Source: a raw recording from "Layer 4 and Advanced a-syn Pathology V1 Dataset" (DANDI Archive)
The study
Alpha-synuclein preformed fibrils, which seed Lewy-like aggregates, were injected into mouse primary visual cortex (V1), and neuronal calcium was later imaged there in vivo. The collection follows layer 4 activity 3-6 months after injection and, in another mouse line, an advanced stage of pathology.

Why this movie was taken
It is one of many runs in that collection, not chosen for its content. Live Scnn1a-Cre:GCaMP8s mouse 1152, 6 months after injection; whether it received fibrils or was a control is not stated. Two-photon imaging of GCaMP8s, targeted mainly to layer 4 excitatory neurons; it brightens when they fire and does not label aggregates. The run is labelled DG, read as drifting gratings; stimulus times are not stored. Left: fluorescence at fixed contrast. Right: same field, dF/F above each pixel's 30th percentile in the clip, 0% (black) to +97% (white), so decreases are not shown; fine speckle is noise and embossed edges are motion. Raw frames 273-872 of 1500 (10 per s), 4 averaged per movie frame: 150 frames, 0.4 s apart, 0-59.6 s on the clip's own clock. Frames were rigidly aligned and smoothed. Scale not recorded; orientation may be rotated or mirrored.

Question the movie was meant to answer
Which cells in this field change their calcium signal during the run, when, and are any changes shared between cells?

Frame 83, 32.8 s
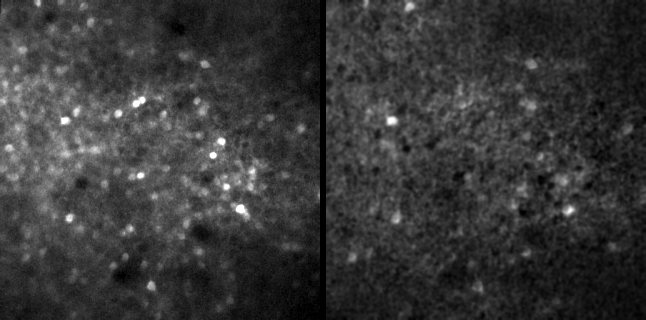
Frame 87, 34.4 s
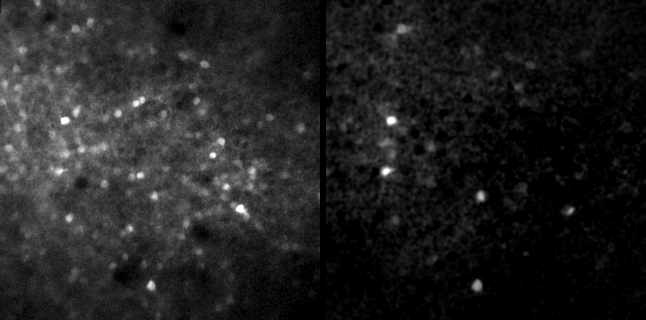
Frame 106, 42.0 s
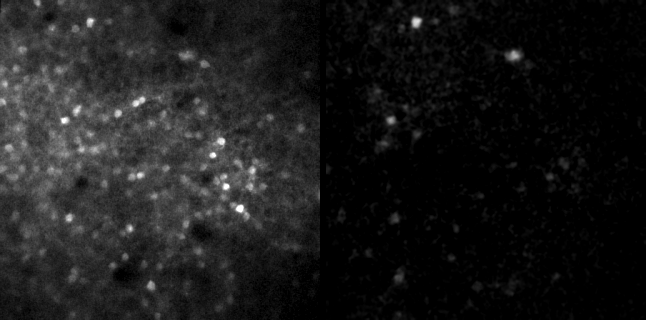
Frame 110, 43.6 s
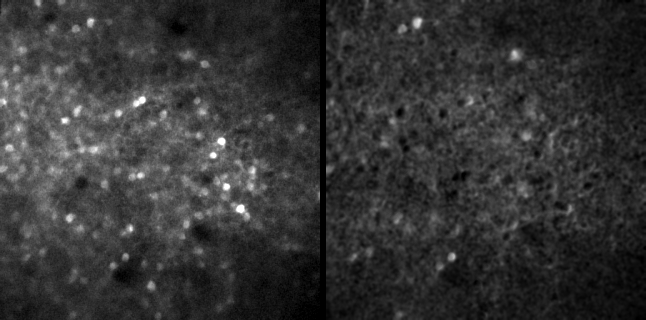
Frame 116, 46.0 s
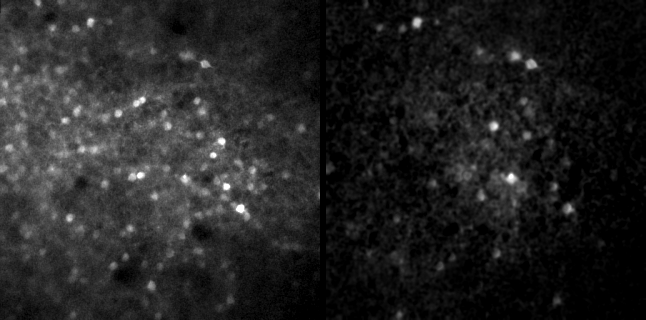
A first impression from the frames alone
Distant neurons are active together in three separate episodes. Seen: the upper left-side and below-center neurons are raised together at about 34-37, 51-53 and 58.4-59.6 s, and the lower left-side cell joins the first two times. Between episodes the field goes nearly quiet, and at 37.2 s these cells are still raised with almost no haze, so common haze does not explain the overlap. Their onsets differ by seconds, and the upper left cell also fires without the others near 40.8 and 49 s, so the coupling is conditional. Inference: a shared preferred grating or a loosely linked layer 4 ensemble.

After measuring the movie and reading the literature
Distant visual neurons repeatedly light up together
Two widely spaced nerve cells in a mouse's visual cortex were active together in three stretches of a one-minute recording, and a third in two of them, but many other cell pairs there overlapped as much and every other movie opened held similar groups, so this looks like ordinary shared activity of unidentified cause.

What cannot be tested comes first. The stimulus log, behaviour records, injection status and 900 of 1500 raw frames are missing, and no other movie shows these cells. The cause of the shared activity is therefore unresolved.

Layer 4 neurons are expected to share activity: they receive common thalamic input, some prefer the same grating, and arousal moves many at once. The question was whether three separated cells do more than that.

The sighting holds. With local haze removed, the upper-left and below-centre cells are raised together in 3 of 3 named episodes, and the lower-left cell in 2 of 3. Field neuropil hardly correlates with them and registration is good at the episodes, though across the clip the cells correlate weakly (0.15-0.35) with image match. Averaging to 0.4 s could not create overlaps lasting seconds, but a 60 s excerpt with three episodes, picked by eye, leaves room for chance.

The strength needs trimming. Whole-clip correlations of 0.72-0.80 are inflated by drift: from 32 s they are 0.42-0.64. These still exceed every circular shift, and all three cells are high together in 12 frames against 2.9 expected; but 69-276 of 1430 distant pairs correlate as well, and 19-26 of 230 similarly active pairs overlap as much. The first reader's lone upper-left firing near 40.8 s is not quite alone, and two further cells join near 51.5 s.

Co-active distant trios exceed shifted traces in 6 of 6 movies, one of them spontaneous. In this movie the strict form of that count fails: after removing drift, common signal and movement terms, 98 trios above r 0.7 become 0. At r 0.5, 19 remain against a null of 4. All five other movies keep an excess at both thresholds.

A shared grating remains possible, at about 25%. Cells show a 4.0 s rhythm in 5 of 5 stimulus movies and not in the one spontaneous run, which I infer to be the trial cadence. But the trio's onsets scatter across it, by a weak test, and the other cells' pattern barely recurs across episodes. A private ensemble is less likely, at about 5%. Ordinary shared variability, at about 65%, fits best.

The record reports nothing of this, and no source paper was found. The nearest opened paper, PMC8376248, already describes co-active groups in spontaneous and grating-driven mouse visual cortex; only the layer 4 setting differs. In fibril-seeded mice, somatosensory correlations rose only during whisking (PMC8643497). No disease claim follows.

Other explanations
1. Shared preferred grating, about 25%; the needed test, alignment to stimulus times, cannot be run.
For: cell-level power peaks at 4.0 s in 5 of 5 DG movies and not in the 1 spontaneous run, so a 4 s cadence is inferred; the trio's 4 s block means correlate at 0.82-0.93, which slow drift would also raise.
Against: onsets scatter in 4 s phase (A 0.8, 2.4; B 0.8, 1.6, 2.8; C 2.0, 3.6); own 4 s power only 22nd-71st percentile; the main movie's whole-field signal has no 4 s rhythm (p=0.52); the other cells' pattern recurs weakly across episodes (0.25, -0.06, 0.29; null 95th percentile 0.22-0.25). The phase test is weak: other cells' onsets are only 88th percentile at 4 s.
2. Specific, privately coupled layer 4 ensemble, about 5%. For: coincidence exceeds shifts even after 32 s. Against: extra members, onsets seconds apart, 69-276 of 1430 pairs as correlated.
3. Focus, motion or haze, about 4%. For: r of 0.15-0.35 with template match, and poorer match in the first 10 s. Against: good registration in the episodes, neuropil r near 0, and whole-clip r 0.69-0.76 when the first 10 s are dropped.
4. Fibril-induced hypersynchrony, about 1%: injection status unknown, no identified control.

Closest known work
Nearest, PMC8376248 (opened at matched passages): co-active ensembles in mouse visual cortex in spontaneous and drifting-grating activity, defined by significant pairwise coactivity. Same phenomenon; differs in layer 2/3, GCaMP6, and tracking over days. What is left as new: only the setting (Scnn1a layer 4, GCaMP8s, fibril-study mouse), not a new behaviour.
PMC5955581 (opened at passages): pairwise covariation and triplet motifs in V1 layer 2/3 during gratings; mean correlations weak.
PMC8643497 (opened at passages): PFF-seeded mice, S1 layer 2/3; correlations raised only during whisking, tested against circularly shifted data.
PMC5519560 (opened at passages): V1 neuropil noise correlations coherent over at least 200 um; bears on haze.
PMC6971207 (opened at passages): Scnn1a layer 4 calcium imaging with gratings; no ensemble test in the passages read.
PMC11015011, PMC5746254: search abstracts only, not opened.

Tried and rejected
- Haze, motion: not supported for the episodes, though a weak link to template match remains.
- Whole-clip correlation as the effect size: rejected; from 32 s it is 0.42-0.64.
- Raw count of 98 trios at r>0.7: not robust; 0 after strict cleaning, 19 at r>0.5.
- Coupling made only by the three episodes: without them r is 0.63-0.80, but slow drift contributes.
- 4 s whole-field rhythm: absent in the main movie, present at cell level. Trio locked to it: not found, weak test.
- Same cells elsewhere: fields do not match.
- Display processing: right-panel baseline bypassed by using the left panel. Averaging 4 raw frames to 0.4 s cannot make overlaps lasting seconds. The left panel is 8-bit and clipped (up to 207 pixels a frame), which can blunt peaks. The 60 s excerpt (600 of 1500 raw frames) is the real limit: three episodes, the last cut by the clip's end, so chance selection cannot be excluded.

